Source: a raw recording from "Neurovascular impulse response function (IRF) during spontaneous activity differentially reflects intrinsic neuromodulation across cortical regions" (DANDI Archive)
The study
The authors use widefield imaging of dorsal cortex in awake, head-fixed mice to ask how spontaneous neuronal activity relates to haemodynamics and neuromodulator release. Single cells are not resolved.

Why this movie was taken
It is one of many resting-state recordings, not chosen for what it shows; no stimulus or drug is stated. Male Thy1-jRGECO1a mouse with a cannula; window over one hemisphere, anterior up (possibly rotated or mirrored). Three panels show the same field: left, population neuronal calcium (jRGECO1a); middle, norepinephrine (GRAB-NE); right, total haemoglobin (blood volume from reflectance). Brighter is more, relative to each pixel's clip median, so steady levels are removed. Fluorescence was corrected for haemoglobin absorption, but vessel artefacts can remain; motion and bleaching were not corrected. The clip covers 0-54 s, 0.3 s per frame; in the middle and right panels every second frame is interpolated. Spatial scale not recorded. Measured separately: pupil about 58-60% of eye diameter until 12 s, lowest (37%) at 20-22 s, then 48-60% (recording median 38); whisking and body movement mostly low at 4-18 s, higher before and after.

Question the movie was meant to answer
How do calcium, norepinephrine and blood volume vary across cortex and time during spontaneous activity, and does their relationship depend on arousal?

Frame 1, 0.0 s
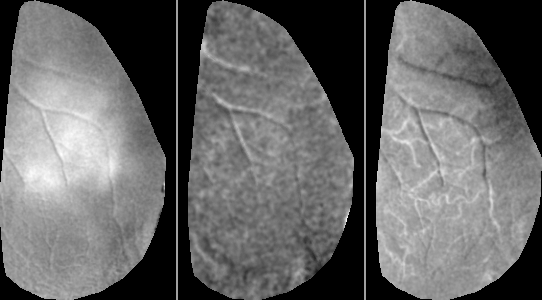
This is the dorsal cortex of an awake mouse, where excitatory neurons, noradrenergic axons and blood vessels share the same tissue. jRGECO1a, driven by Thy1, reports summed calcium in pyramidal cells and their neuropil. GRAB-NE reports norepinephrine, released mainly by locus coeruleus axons that branch widely across cortex. Haemoglobin reports blood volume. From other work, local activity dilates arterioles within about a second or two, while norepinephrine rises with arousal and can constrict vessels. The recording asks how these influences combine as arousal drifts without a stimulus.

The animal starts aroused: its pupil is wide and whisking and movement are elevated. Pyramidal populations are active in patches across central cortex, with the strongest calcium in a medial patch and a more lateral area, and a fairly sharp posterior border. This is probably somatosensory and adjacent motor cortex engaged by movement, with posterior, probably visual, cortex much quieter. Norepinephrine shows no matching patches, being nearly uniform apart from vessel-shaped residues. Thin, winding vessels, probably pial arterioles, hold more blood than their clip median through central and posterior cortex, suggesting dilation, whereas the straighter, probably venous trunks and anterolateral tissue hold less. One frame cannot show whether this calcium drove that dilation.

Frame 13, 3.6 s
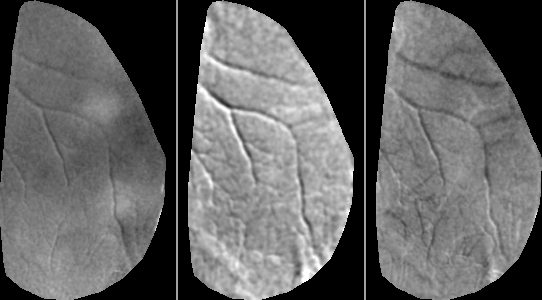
Pyramidal populations in central cortex fire a widely shared burst, fade, then join one more broad burst before falling quiet. Calcium spreads from the initial patches to fill the central region by 0.6 s, then loses about two thirds of its rise by 2.1 s. Lateral and anterolateral patches follow, and at 3.0 s activity rises in almost every region, most strongly in posterior cortex. By 3.6 s central calcium is just below its clip median, while posterior neurons remain mildly active.

The winding central vessels hold most blood at 1.8 s, about a second after the calcium peak. This timing supports their being arterioles and fits neurovascular coupling, although they were already enlarged at the start, so earlier activity or arousal probably contributed. They then lose that blood by 3.0 s, while central calcium is still clearly raised, so withdrawn local firing does not explain the fall and a constricting influence may add to it.

Norepinephrine is a candidate: GRAB-NE averages about 2% above its median in every region at 2.4-3.6 s, as expected of diffuse locus coeruleus release with a wide pupil. Brain motion marks the vessel edges but should not raise whole regions. The signal also jumped at 0.6 s and dropped back quickly, so its exact time course remains tentative.

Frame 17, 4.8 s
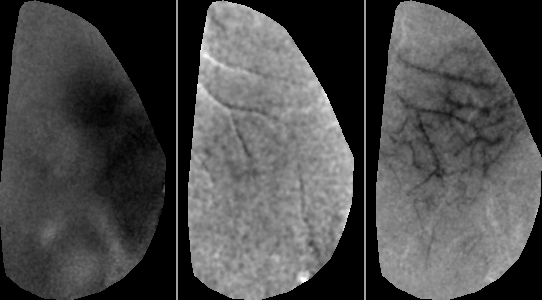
The pial arterioles of central and anterolateral cortex constrict further as local neurons fall quiet. From 3.9 s their winding branches steadily lose blood, and by 4.8 s they stand out as a depleted network, including the central vessels that were fullest at 1.8 s. Central calcium collapsed only between 3.0 and 3.9 s, after these vessels had begun to lose blood, so withdrawn dilating drive can deepen the loss but did not start it. Raised norepinephrine came earlier and could add constriction, but being widespread it does not alone explain why posterior cortex largely escapes. Posterior neurons fired until 3.3 s, which may have kept their vessels filled.

Pyramidal populations in lateral cortex meanwhile fire a separate burst, which strengthens from 3.9 to 4.2 s and spreads anteriorly along the lateral margin by 4.5 s. It collapses within 0.3 s, leaving lateral cortex very quiet, while a small posteromedial patch and an arc remain relatively active, the arc perhaps following visual-area borders. Lateral vessels have not yet visibly refilled, possibly because their response lags. Norepinephrine eases slightly, most clearly centrally. Movement subsides around now while the pupil stays wide.

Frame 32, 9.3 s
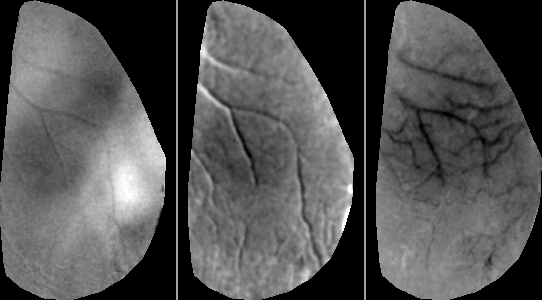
Pyramidal populations in lateral cortex fire a run of brief bursts, roughly half a second to a second apart, separated by near silence. A posterolateral focus fires at 5.1 s and again at 5.7 s, lateral cortex at 6.3 and 7.2 s, a narrow posterolateral band at 8.1-8.4 s, anterolateral cortex at 8.7-9.0 s, and lateral cortex very strongly at 9.3 s. Anterior cortex joins several of these, most clearly at 6.9-7.2 and 9.3 s, while central cortex stays comparatively quiet, so the fluctuation is regional. With movement low, this probably reflects internally generated slow synchrony, although the pupil is still wide.

Norepinephrine drifts down in every region, most clearly in central cortex, consistent with weaker locus coeruleus output before the pupil narrows. Strong paired vessel edges at 7.2-8.4 s betray brain motion, so only the broad decline is usable.

Central arterioles remain depleted despite this fall, perhaps because local neurons stay quiet. Anterolateral vessels did not refill after the 4.2-4.5 s burst; they deplete further until 7.8 s and only begin to recover by 9.3 s. Their own neurons fired at 8.7-9.0 s, so this may be the start of a local response.

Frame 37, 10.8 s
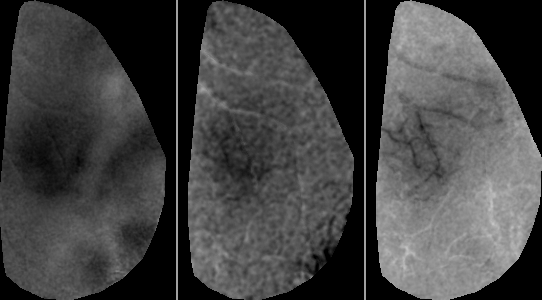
Blood returns across most of cortex, most strongly to anterolateral and lateral vessels and only partly to the central arterioles. Between 9.0 and 10.2 s the anterolateral and lateral deficits nearly vanish, a gain of about 4 µM, and fine posterior and lateral vessels stand out as filled by 10.5-10.8 s. Anterolateral neurons fired at 8.7-9.0 s and lateral neurons at 9.3 s, so a lag of about a second fits neurovascular dilation. Central arterioles regain some blood although their neurons stayed quiet, and every region gains together, so a shared or conducted component probably contributes. By 10.8 s central and anterolateral vessels are already losing blood again.

Lateral pyramidal populations keep alternating: calcium collapses by 9.6 s, returns at 10.2-10.5 s, then falls again by 10.8 s, when central cortex reaches its quietest level of this interval.

Norepinephrine falls further by 10.8 s, most in central cortex, while vessel edges are weak, so motion explains this less well. The drop comes after the refilling began, so it did not start it. The central focus overlaps low calcium and low blood volume, so imperfect haemoglobin correction may contribute there.

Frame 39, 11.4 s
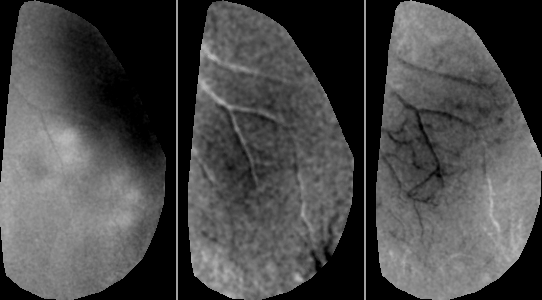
Pyramidal populations fire a burst that shifts from lateral into central cortex within about 0.3 s. At 11.1 s a large lateral domain and a weaker posterior one switch on while central cortex stays quiet. By 11.4 s calcium is raised across central, medial and posterior cortex, with a central focus and smaller lateral foci, as anterolateral cortex falls silent. With movement low, this probably reflects an internally generated wave or sequential recruitment through intracortical or thalamic connections; 0.3 s sampling cannot separate these.

The vessels move the other way: central branches lose more blood, depletion extends posteromedially, and the recent posterior refilling fades, while a lateral vessel stays full. This is too early to be a response to central firing and more likely follows the preceding central quiet.

Norepinephrine shows no matching wave and stays lowest centrally. Its bright lines overlie depleted vessels, suggesting motion or imperfect haemoglobin correction rather than local release.

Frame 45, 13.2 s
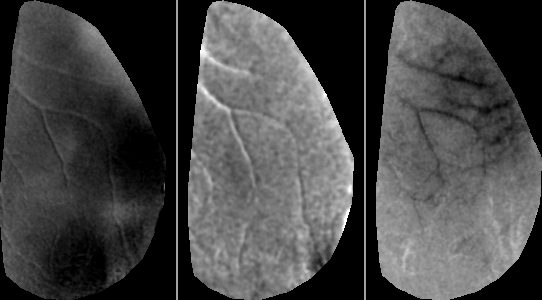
Blood returns to the central arterioles about a second after their neurons fired, as neurovascular coupling predicts, and then begins to drain away. The medial and central branches start losing their deficit by 12.0 s and have largely faded into the surrounding tissue by 12.6 s, when posterior vessels also fill, but central blood volume is falling again by 13.2 s. Anterolateral cortex, which was silent at 11.4 s, regains little and ends the interval more depleted than it began. This regional difference favours local neuronal drive over a single global vascular signal.

The pyramidal burst meanwhile breaks up. Calcium falls broadly after 11.7 s, leaving a fading central focus and a posterolateral one that lingers to 13.2 s, while lateral cortex and, from 12.6 s, a posterior domain fall silent. Activity reappears along the anterior margin at 13.2 s.

Norepinephrine appears to rise everywhere by 13.2 s, but this is one sample and vessel edges emerging in the calcium signal suggest brain motion, so release is uncertain. Its central deficit fades as blood returns, strengthening the suspicion of imperfect haemoglobin correction.

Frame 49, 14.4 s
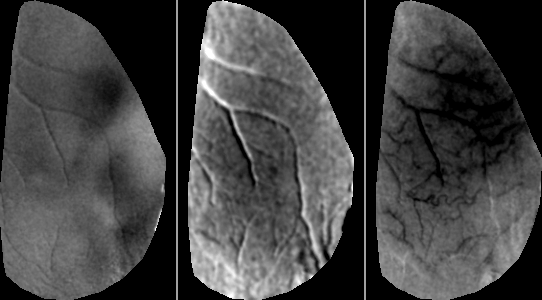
The pial arterioles lose blood again as the drive from the last burst runs out. Central branches, fullest at about 12.6 s, deplete steadily, and by 14.4 s the loss extends to fine medial and posterior vessels and deepens anterolaterally, leaving cortex with its lowest average blood volume so far. Central calcium began falling after 11.7 s and the posterior domain was silent from 12.6 s, so a lag of about a second fits withdrawn dilation. Calcium is low almost everywhere by 13.2 s, so widespread quiet could explain much of the spread, although a shared vascular component may add to it.

Pyramidal populations meanwhile hand activity between regions. A posterolateral focus flares at 13.5 s, fades and partly returns at 14.1 s; the posterior domain recovers at 13.8 s, dips, then recovers again. By 14.4 s lateral cortex switches on within 0.3 s, leaving an anterolateral patch quiet. Its vessels have had no time to respond.

Norepinephrine falls centrally again, so the rise at 13.2 s was brief. The deficit persists at 14.1 s when vessel edges fade, so motion alone cannot explain it, but it again tracks low blood volume, keeping imperfect haemoglobin correction possible. Low norepinephrine is at least not accompanied by dilation here.

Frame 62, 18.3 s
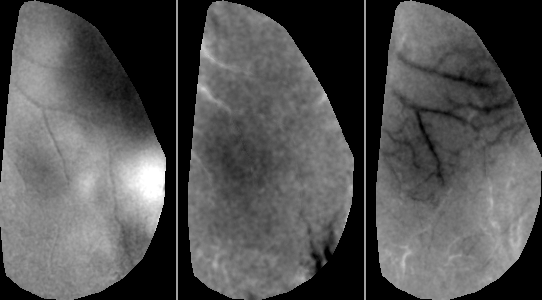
Pyramidal populations extend their swings between silence and firing into posterior cortex as the pupil narrows and movement stays low, consistent with stronger slow synchrony at lower arousal. Lateral firing ends by 14.7 s, when the posterior domain fires briefly; by 15.6 s lateral cortex and that round posterior domain are deeply quiet while a posterolateral patch is active. Posterior calcium recovers by 16.2 s, and lateral cortex bursts at 17.1-17.4 s. At 18.0 s the whole posterior and posteromedial cortex falls abruptly silent, then recovers within 0.3 s as lateral cortex fires very strongly at 18.3 s, with a smaller central focus, while anterolateral neurons fall silent.

Blood begins returning to posterior cortex from 15.0 s, shortly after its 14.7 s firing, and to lateral cortex mainly by 18.0 s, within a second of the 17.1-17.4 s burst, so local coupling can explain both. Central and anterior trunks remain depleted.

Norepinephrine stays low, lowest centrally even when vessel edges fade. The deficit persists as central tissue partly refills, slightly weakening the haemoglobin explanation, but low release remains unproven. If release is low, it does not by itself dilate these vessels, because central blood volume stays far below its median.

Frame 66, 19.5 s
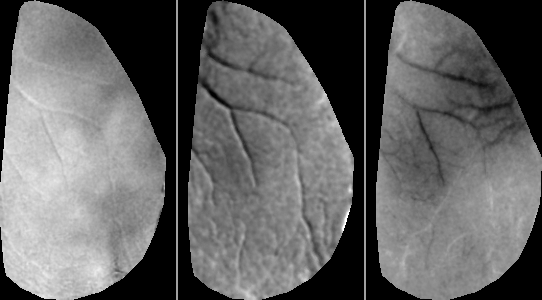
Pyramidal populations switch from patchy, alternating bursts to firing shared by nearly the whole cortex, as movement resumes. The strong lateral burst collapses by 18.6 s, and by 18.9 s calcium is low over central and lateral cortex, with only a faint central focus, while posterior cortex stays near its median. Activity returns within 0.3 s at 19.2 s across central, medial and posterior cortex, strongest in a focus bordering the still-quiet lateral domain. By 19.5 s lateral and anterior populations have joined, and calcium is above its median almost everywhere. A down-then-up sequence could belong to slow synchrony, but whisking and body movement both rise at 18-20 s, so movement-related arousal or sensorimotor drive is the likelier trigger. Two-second movement averages cannot show which came first.

Vessels have barely answered yet. Central trunks stay depleted, anterolateral cortex still lacks blood after its long quiet, and lateral and posterior tissue remains relatively full, fitting the earlier lateral firing.

Norepinephrine edges up from its low level to near its median by 19.2 s, but vessel edges change polarity soon afterwards, as brain motion would produce, so the rise is uncertain.

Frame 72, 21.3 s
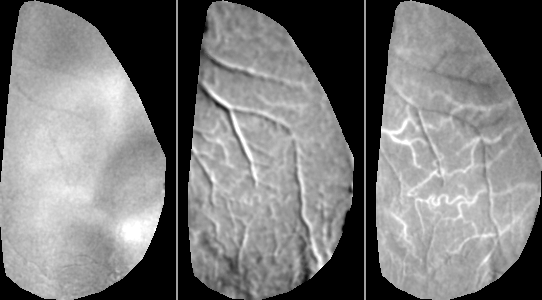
Pial arterioles now dilate across central and posterior cortex. Their winding branches emerge by 20.4 s, about a second after the 19.2 s recruitment, and keep filling through 21.3 s, while anterolateral cortex loses its deficit last. The lag fits neurovascular coupling, and the breadth matches the breadth of firing. Straight trunks stay relatively depleted beside these filled branches, as expected of veins.

Pyramidal populations stay active throughout cortex, with calcium averaging 4-7% above its median; only the pattern on top shifts. Lateral cortex fires strongly at 19.8 s, firing eases at 20.1 s, and by 20.4 s medial and central cortex peak, with intense central and posterolateral foci around a sharply bounded lateral domain that is less active but still above its median. At 21.3 s the posterolateral focus is brightest, with central and anterolateral firing still high. The sharp border suggests area-specific circuits.

The pupil averages its smallest here while whisking reaches its highest level so far. Pupils normally dilate within about a second of a whisking twitch in mice (PMC13326863), so pupil size alone is a poor guide to arousal at this moment.

Norepinephrine rises in every region by 21.0 s, as diffuse release with movement would produce, but strong vessel edges accompany it, leaving its size unresolved.

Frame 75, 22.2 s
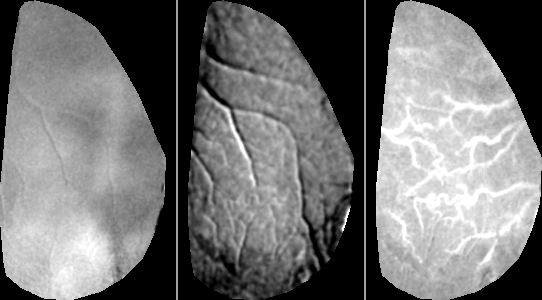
The pial arterioles dilate much further, now as one network: from 21.3 to 22.2 s their winding branches fill and widen from medial to lateral cortex, and tissue blood volume rises around them, anterior cortex included. This follows about two seconds of raised firing in every region. The lateral domain also fired strongly at 19.8 s and stayed above its median, so local drive can account for filling there and for most of the size of this dilation. In other awake mice, brief body movements also drive large blood-volume rises (PMC8802326). Filling this abrupt and simultaneous may still include conducted dilation or a shared vascular drive. The straight trunks lose their deficit last, mostly by 22.2 s, as expected if they are veins receiving blood downstream.

Pyramidal activity meanwhile concentrates in the posterior, probably visual, domain. The posterolateral focus ends by 21.6 s as this domain switches on, then spreads through it by 22.2 s while central and lateral calcium eases. Posterior arterioles were already filling, so this burst did not start their dilation.

Norepinephrine cannot be read cleanly: GRAB-NE falls in anterior and posterior cortex as blood peaks but stays higher centrally, with faint arteriole traces at 21.9 s, suggesting blood contamination.

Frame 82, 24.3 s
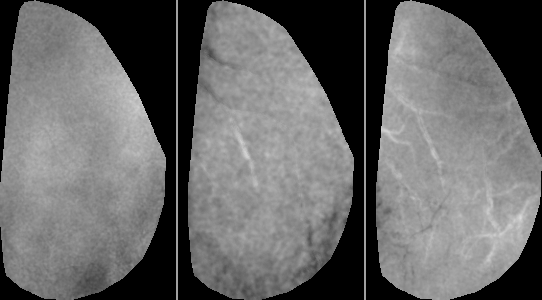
The pial arterioles constrict across cortex within about two seconds, as firing fades and the pupil rewidens. Their winding branches stay full until 22.8 s, thin by 23.4 s, and by 24.3 s remain filled mainly posterolaterally. Straight trunks lose blood too, but keep more than the tissue beside them, which supports their being veins draining the preceding dilation.

Pyramidal populations in the posterior domain fire their strongest burst yet at 22.5-22.8 s, with small central foci and a less active lateral domain. Calcium then falls over most of cortex from 23.1 s, while activity passes to anterolateral cortex at 23.7-24.0 s before weakening. Posterior arterioles hold their blood longest, until 23.4 s, and drain as their neurons fall quiet, so local coupling fits there. Anterolateral arterioles do not fit: they lose all their extra blood by 24.0 s while their neurons keep firing. Central vessels also start losing blood before central calcium falls, so a shared constricting influence probably adds to the withdrawn drive.

Norepinephrine is a candidate: GRAB-NE rises across most cortex by 24.0 s as motion edges fade. Haemoglobin correction could contribute, since blood falls at the same time and the central trunk appears in the signal.

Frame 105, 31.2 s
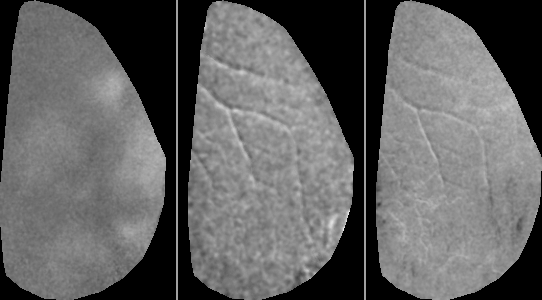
Pyramidal activity becomes sparse and regional, and the large vascular swings subside. The pupil is wide again and whisking continues while body movement eases, as expected if arousal breaks up the slow synchrony. Central and posterior calcium settles near its median by 25.5 s, while lateral and anterolateral neurons keep firing weakly. The main exception comes at 29.1 s, when anterolateral, anterior and central populations fire together and fall back within 0.3 s. Distinct anterolateral and posterolateral foci follow at 30.0 s, with lateral cortex joining by 30.3-31.2 s. Movement-related sensorimotor drive is a probable cause.

The arterioles complete their constriction by about 25 s, when some medial and posterior branches are depleted, and average blood volume then stays within about half a micromolar of its median. After the 29.1 s burst, anterolateral and central blood volume dips and then rises by 1.5-2 µM to 30.6 s, a small response in keeping with local coupling. Only faint fine posterior branches stand out at 31.2 s.

Norepinephrine looks mildly raised until about 26 s and then near its median, so sustained constriction is not evident. Paired vessel edges, strongest at 27.6 s, indicate brain motion.

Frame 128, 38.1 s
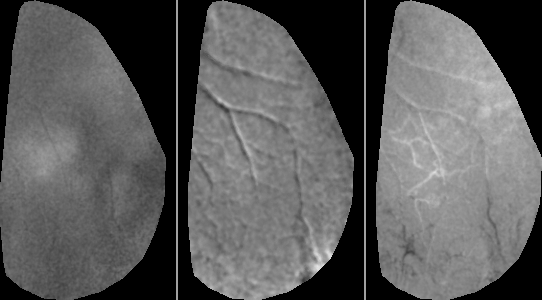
Local neurovascular coupling shows clearly here: arterioles fill in the same regional order as pyramidal firing, about a second later. Calcium falls broadly by 32.4 s and fine central and posterior vessels are depleted at 33.6 s. Lateral neurons then burst at 33.3-33.6 s, the posterior domain at 34.8 s and a central focus at 36.6-37.2 s. Lateral and anterolateral branches fill by 34.8 s, posterior and posteromedial ones by 35.4-36.0 s, and central ones by 37.8 s, when posteromedial branches are already depleted. A single shared vascular drive would not produce this sequence. A shared component is still present, because all regions lose blood together at 33.6 s and central arterioles gain some at 35.4 s, before the central focus fires.

The pupil is still fairly wide, so arousal does not abolish local bursts or coupling.

GRAB-NE looks higher at 33.6 s and lower at 34.8 s, opposite to blood volume. Noradrenergic constriction could explain this, but so could residual haemoglobin absorption; reversing vessel edges indicate motion, and arteriole traces at 35.7 s suggest contamination.

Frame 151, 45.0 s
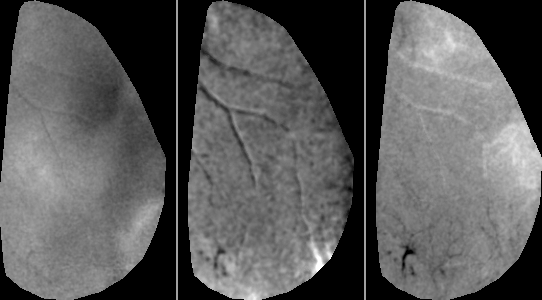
Local neurovascular coupling now repeats in two separate territories. After a broad calcium drop at 39.3 s, pyramidal populations in central, medial and posterior cortex switch on at 39.9 s. Central firing peaks at 40.2 s and posterior firing at 40.5 s, when central cortex is already fading, while anterolateral and lateral neurons stay quiet. The winding arterioles over the active territory begin filling within about half a second and dilate strongly by 41.4 s, but lose that blood by 42.6 s as posterior neurons fall quiet.

Lateral neurons then fire from 41.7 s, most intensely at 42.6 s, and stay active until about 43.8 s. The arterioles directly over them fill by 43.2-43.8 s while posterior cortex does not. By 45.0 s their branches have thinned but blood remains in the surrounding tissue, probably as it passes into capillaries and small veins, and posterior vessels are depleted. Calcium is then raised centrally and in a posterolateral band, whose vessels have not yet responded.

Norepinephrine shows no wave that could direct this pattern. GRAB-NE's vessel edges at 40.5-42.6 s indicate motion, and the posteromedial vessel appearing in it at 45.0 s suggests blood contamination.

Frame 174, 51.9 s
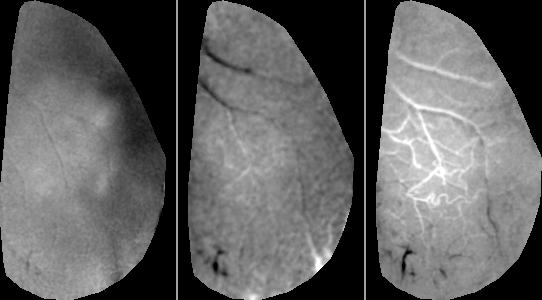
Local neurovascular coupling keeps shifting blood between central and lateral cortex. The central arterioles fill by 46.2 s, about a second after their pyramidal neurons were active, and have lost that blood by 46.8-47.4 s, with central calcium already low at 46.2 s. Lateral neurons fire at intervals from 46.8 to 48.6 s, following anterolateral activity at 46.2 s. Blood rises in lateral tissue by 48.0 s and again at 49.8 s, when local firing has ended.

Central neurons then fire two strong bursts, at 49.8-50.1 s and 51.0-51.6 s, and weaken by 51.9 s, leaving foci beside a quiet lateral domain. Central arterioles are dilated by 50.4 s and strongly so by 51.0 s, within about a second of the first burst, as local coupling predicts. The central trunk gains blood with them, so its filling here does not separate veins from arterioles.

The pupil is fairly wide, so high arousal does not prevent large dilation, which weakens the idea that norepinephrine restrains it. GRAB-NE rises centrally with arteriole traces at 51.9 s, which suggests blood contamination; earlier edges indicate motion.

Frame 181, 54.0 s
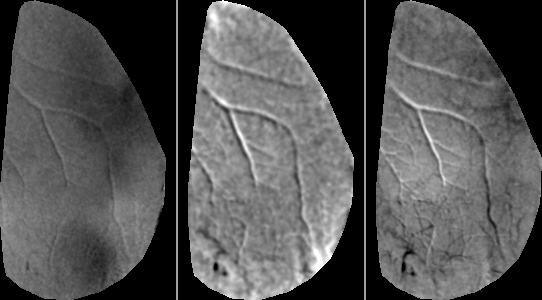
The central pial arterioles reach peak dilation and then constrict abruptly. Their winding branches and the surrounding tissue gain blood until 52.2-52.8 s, about a second after the strongest central firing, while pyramidal populations in central cortex remain moderately active beside the quiet lateral domain. Central calcium wanes, with one brief recovery at 53.1 s. By 53.4 s most branches have thinned, and by 54.0 s fine posterior ones are depleted. Withdrawn local drive fits the order, but loss this fast and extending into anterior tissue suggests a shared constricting component too.

The straight trunks keep more blood than the tissue around them, as expected of draining veins, although their own level also falls. The central trunk broadens at peak and then thins, so an arteriole probably runs beside it.

Pyramidal activity passes to a posterolateral patch by 53.4-53.7 s as a round posterior domain falls silent.

GRAB-NE is raised centrally with blood volume at 52.8 s, then shows the same trunks, with paired edges, as the other signals. Contamination and motion therefore leave norepinephrine's part in the constriction unproven.

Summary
Pyramidal populations, arterioles and locus coeruleus axons share this cortex: local firing usually dilates arterioles about a second later, and norepinephrine may add constriction. The movie shows the first link well. Central neurons fire at 0-1 s, fall quiet after 3 s, and their arterioles deplete. Lateral neurons then fire repeated brief bursts while movement is low, and blood volume falls to its lowest at 14.4 s. As movement resumes, firing becomes shared across nearly the whole cortex from 19.2 s and stays raised until about 24 s. Arterioles dilate across cortex, peak at 22.2 s and constrict by 24.6 s as firing fades. Activity is then sparser and blood volume nearly uniform, apart from a brief anterior and central burst at 29.1 s. From 33.6 s, regional bursts return and arterioles follow in the same order, ending with a large central dilation at 52.2-52.8 s that is lost by 54.0 s. Straight trunks, probably veins, lose their deficit later than arterioles at 21-23 s. Norepinephrine shows no regional waves that can be trusted, only a slow decline after the first five seconds and a partial recovery from about 19 s.

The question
Partly answered. Calcium varies by region within fractions of a second, and blood volume follows locally, best matched at a lag of 0.6-1.2 s in every region. The widespread dilation at 21-23 s is about as large as the widespread firing before it predicts. What local firing explains less well is rapid blood loss, in central arterioles at 1.8-3.0 s and anterolateral ones at 22.2-24.0 s, while neurons there were still active. GRAB-NE was raised or rising at both times, but residual haemoglobin absorption could do the same. Norepinephrine is only partly resolved: fine vessel edges reflect brain motion, and the central signal follows blood volume too closely to trust, whereas the slow, cortex-wide drift is more credible. Low norepinephrine at 9-18 s came with low, not high, blood volume. Dependence on arousal is unproven. Average calcium and blood volume rise and fall with movement, but not with pupil size, and the largest dilation coincides with both the smallest pupil and renewed whisking. This is one arousal cycle in one animal.

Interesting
1. Central and lateral populations often alternate, with a sharply bounded lateral domain that is less active than its neighbours at 20.4-22.8 s and falls below its median at 49.5-52.8 s. This could reflect inhibition between areas or separate thalamic drive. I am confident of the pattern, not the cause. Area mapping, lagged correlations over long recordings and silencing one domain would test it.

2. Anterolateral arterioles lose all their extra blood by 24.0 s while neurons beneath them keep firing, yet anterolateral vessels refill about a second after their neurons fire at 8.7-9.0 s. Returning arousal may override coupling, or a dilation may end faster than its drive. Confidence is moderate for the mismatch, low for the mechanism. Locus coeruleus stimulation or local adrenergic blockade, with pupil tracking, would test it.

3. The straight trunks hold less blood than neighbouring tissue at 4-20 s but more from about 23 s and again at 41-54 s. In other awake mice, veins distend slowly, over tens of seconds, while arteries reach full dilation in a few (PMC8802326), so these veins may store blood after repeated dilations. Confidence is low, because motion and drift could produce part of this. Motion-corrected recordings or two-photon diameter measurements in identified arteries and veins would test it.

